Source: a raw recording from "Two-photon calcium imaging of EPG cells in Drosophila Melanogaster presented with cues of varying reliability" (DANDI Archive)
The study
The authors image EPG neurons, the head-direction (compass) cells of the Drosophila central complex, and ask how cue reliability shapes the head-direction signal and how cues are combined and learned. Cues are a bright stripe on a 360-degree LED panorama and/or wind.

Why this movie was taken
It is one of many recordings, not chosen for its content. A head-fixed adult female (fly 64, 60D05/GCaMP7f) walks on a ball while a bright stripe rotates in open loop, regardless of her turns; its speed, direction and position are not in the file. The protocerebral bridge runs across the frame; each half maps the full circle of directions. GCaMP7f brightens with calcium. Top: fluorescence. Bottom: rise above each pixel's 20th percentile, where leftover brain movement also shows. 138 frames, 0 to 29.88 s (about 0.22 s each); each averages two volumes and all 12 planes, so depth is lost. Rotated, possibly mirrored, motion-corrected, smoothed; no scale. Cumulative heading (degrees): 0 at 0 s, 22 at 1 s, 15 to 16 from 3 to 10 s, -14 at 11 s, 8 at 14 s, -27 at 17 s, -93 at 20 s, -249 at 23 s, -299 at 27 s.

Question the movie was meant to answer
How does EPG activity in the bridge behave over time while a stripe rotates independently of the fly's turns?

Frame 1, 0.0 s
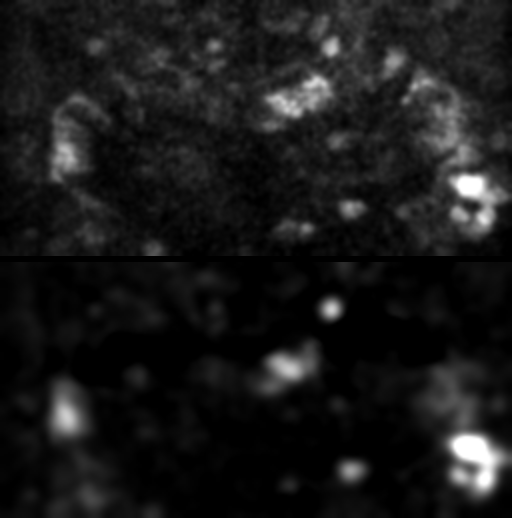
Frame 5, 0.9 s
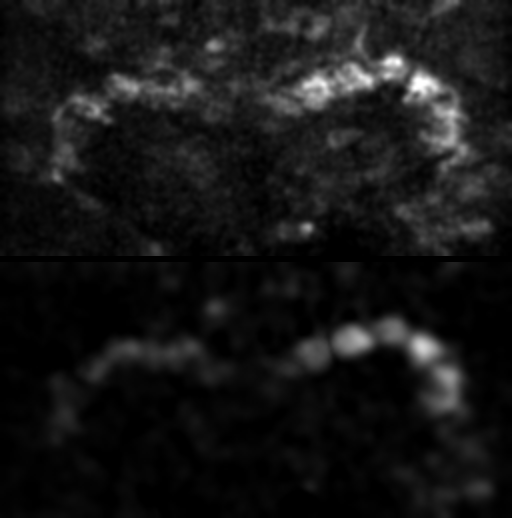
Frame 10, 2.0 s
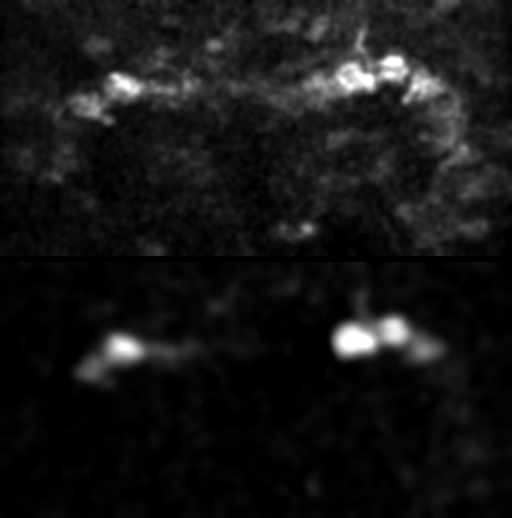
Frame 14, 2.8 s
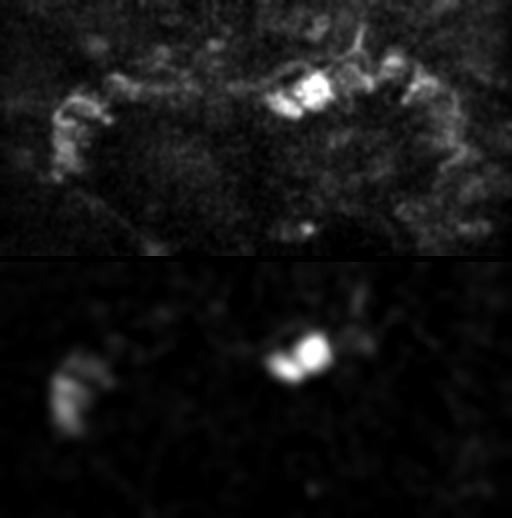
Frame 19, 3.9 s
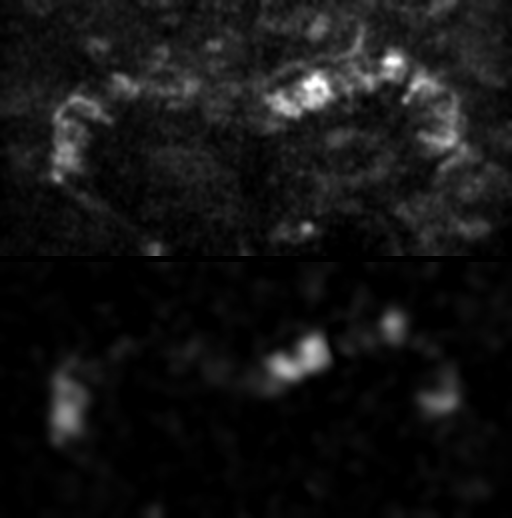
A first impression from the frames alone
Each return past the map edge looks like a graded race between two routes: a forward wrap through the arm and a backward sweep through the middle glomeruli. Seen: the kymograph through a middle glomerulus shows a double pulse in most cycles, a weaker early rise and then the main peak. The early rise is nearly absent near 8.3 s, when the arm carries the bump cleanly. It is weak near 4.4, 11.8 and 15.7 s, when arm and middle glomeruli both light. It merges with the main peak from 19.6 s and is strong near 23.6 s with a clear dip before the main peak, when the arm is nearly dark. Inference: an outward sweep followed by the inward return would cross this glomerulus twice, so the early pulse measures how much activity took the backward route. Circling and rocking would then be extremes of one continuum, with the bump briefly split between both routes in mixed cycles (4.1 s, 24.0 s, 28.1 s). The trade-off is not perfect, since 12.6 s has a strong arm and an earlier weak pulse.

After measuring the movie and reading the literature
Compass lights mid-map early, no clear backward sweep
In most stripe turns this fly's compass map lit up weakly in the middle before the main signal came through; in the three of eight turns where the order could be timed reliably, the middle parts lit together, not in a backward-running sequence.

Tests that fail or cannot be run come first. Stripe position is not in the file, so no cause can be tested. Raw planes are unavailable. Onset order is robust in only 3 of 8 cycles; flash width cannot separate a jump from a blurred sweep.

EPG neurons normally carry one bump. Here it is drawn inward along the right half of the bridge about every 3.9 s as the stripe circles, and must then return to the outer end. The first reader saw a double pulse at mid-bridge and proposed that each return is a race between a forward wrap through the arm and a backward sweep through the middle.

The double pulse is real: separate early peaks in R3 in 4 of 8 cycles, shoulders in 3, nearly absent in 1. Background and residual shift do not change.

The race is not supported. A backward sweep should light R3 before R5. In 3 of 8 cycles no such order appears at any window or threshold (R5-R3 -0.14 to 0.00 s), whereas simulated sweeps of 0.2-0.6 s give +0.18 to +0.38 s and the same estimator detects order in inward wraps (-0.39 s, 5 cycles). In the same fly's faster movie, 4 of 4 rocking returns light R3-R5 together. At 23.1-23.3 s the jump is visible by eye. Against this, three other cycles give positive delays when the window is one frame longer, probably by catching the main pulse, and one cycle without a clear early pulse gives positive delays throughout.

The trade-off with the arm is absent in the mean of the middle glomeruli (rho -0.26, p 0.53, 8 cycles). It is present in R3 (rho -0.76, p 0.03; partial on time -0.72), which supports the first reader there, although several glomeruli were tested and both quantities drift.

Two-volume averaging (0.22 s) and slow GCaMP decay could make a sweep faster than about 0.2 s look simultaneous, and could make a crossfade look like a two-bump state. Depth averaging should not create onset order. The clip is one 30 s excerpt per stripe speed, from one fly, so nothing is claimed for other flies; fly 30 shows simultaneous re-lighting in only 2 wraps.

A rear blind zone (150-210 degrees treated as unseeable) and relief of ring-neuron inhibition are plausible but untested. Nearest work opened is PMC5306390, where bumps slide or jump; mouse resets are reported as continuous. What remains new is a small case in one fly.

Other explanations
1. Backward sweep racing a forward wrap (first reader). For: R3-arm anticorrelation; late cycles have little arm activity; window-dependent positive delays in some cycles. Against: no order in 3 of 3 robustly timed early pulses and 4 of 4 rocking returns; no trade-off in the middle mean. Sweeps faster than about 0.2 s are not excluded: simulated delay passes from -0.35 s (0.1 s sweep) to +0.18 s (0.2 s). About 25%.
2. Crossfade between an old and a new bump, blurred by slow calcium and two-volume averaging. Fits simultaneous onset and the persisting inner bump; overlaps with the best explanation. Against: a small rebound of R1/Lo1 at 23.8 s (R1 0.35 to 0.47), one event. About 40% as the whole story.
3. Missing top arena panel on the fly's right instead of the rear blind zone: not separable without stripe position. About 15% as cause.
4. Locomotion sets pulse size: heading change near the pulse 1, 0, 46, 37, 65, 112, 57 degrees; largest pulse with most turning, nearly absent one when still, but a moderate pulse also when still. Seven cycles cannot decide. About 25% as contributor.
5. Slow drift of the state through the clip: explains part of the apparent trade-off. R6/R7 and left L7 dim together, which argues against local focus loss.
6. Brain movement: rejected. About 2%.

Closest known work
Nearest: PMC5306390 (opened, passages): says the bump may slide or jump to cues and switches between competitors, in a spiking bridge model and citing fly imaging. Same: two transition modes. Left as new here: only that, in one fly, middle glomeruli light together before the main pulse in some returns under a continuously rotating stripe.
PMC12321575 (opened, passages): same dataset family; wider bump with weaker cue; cue shifts sometimes followed. No return-route analysis found.
PMC9729112 (opened, passages): open-loop bar at 18 deg/s, excludes cue-behind times. No flash found in passages read.
PMC10060160 (opened, passages): mouse resets are continuous without secondary bumps. Differs.
PMC5440168 (opened, passages): cites bump resets by cue jumps.
PMC12724720 (opened on keywords only): nothing relevant found.
Kim et al. 2017 (flow versus jump) is recalled, not opened: a lead only.

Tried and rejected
Flash width as evidence for a broad state: rejected, blurred simulated sweeps are as wide. Mean delay over six cycles as the headline: dropped, window-dependent. First 0.15-threshold onset test: noisy, no inner-to-outer order. First sweep simulation: start overlapped R3, redone. Population-vector phase: large steps have low vector length (rho -0.64), equally expected from blur. Flash periodicity: partly built in by picking one onset per cycle. Period of the faster movie: search hit its edge, no claim.

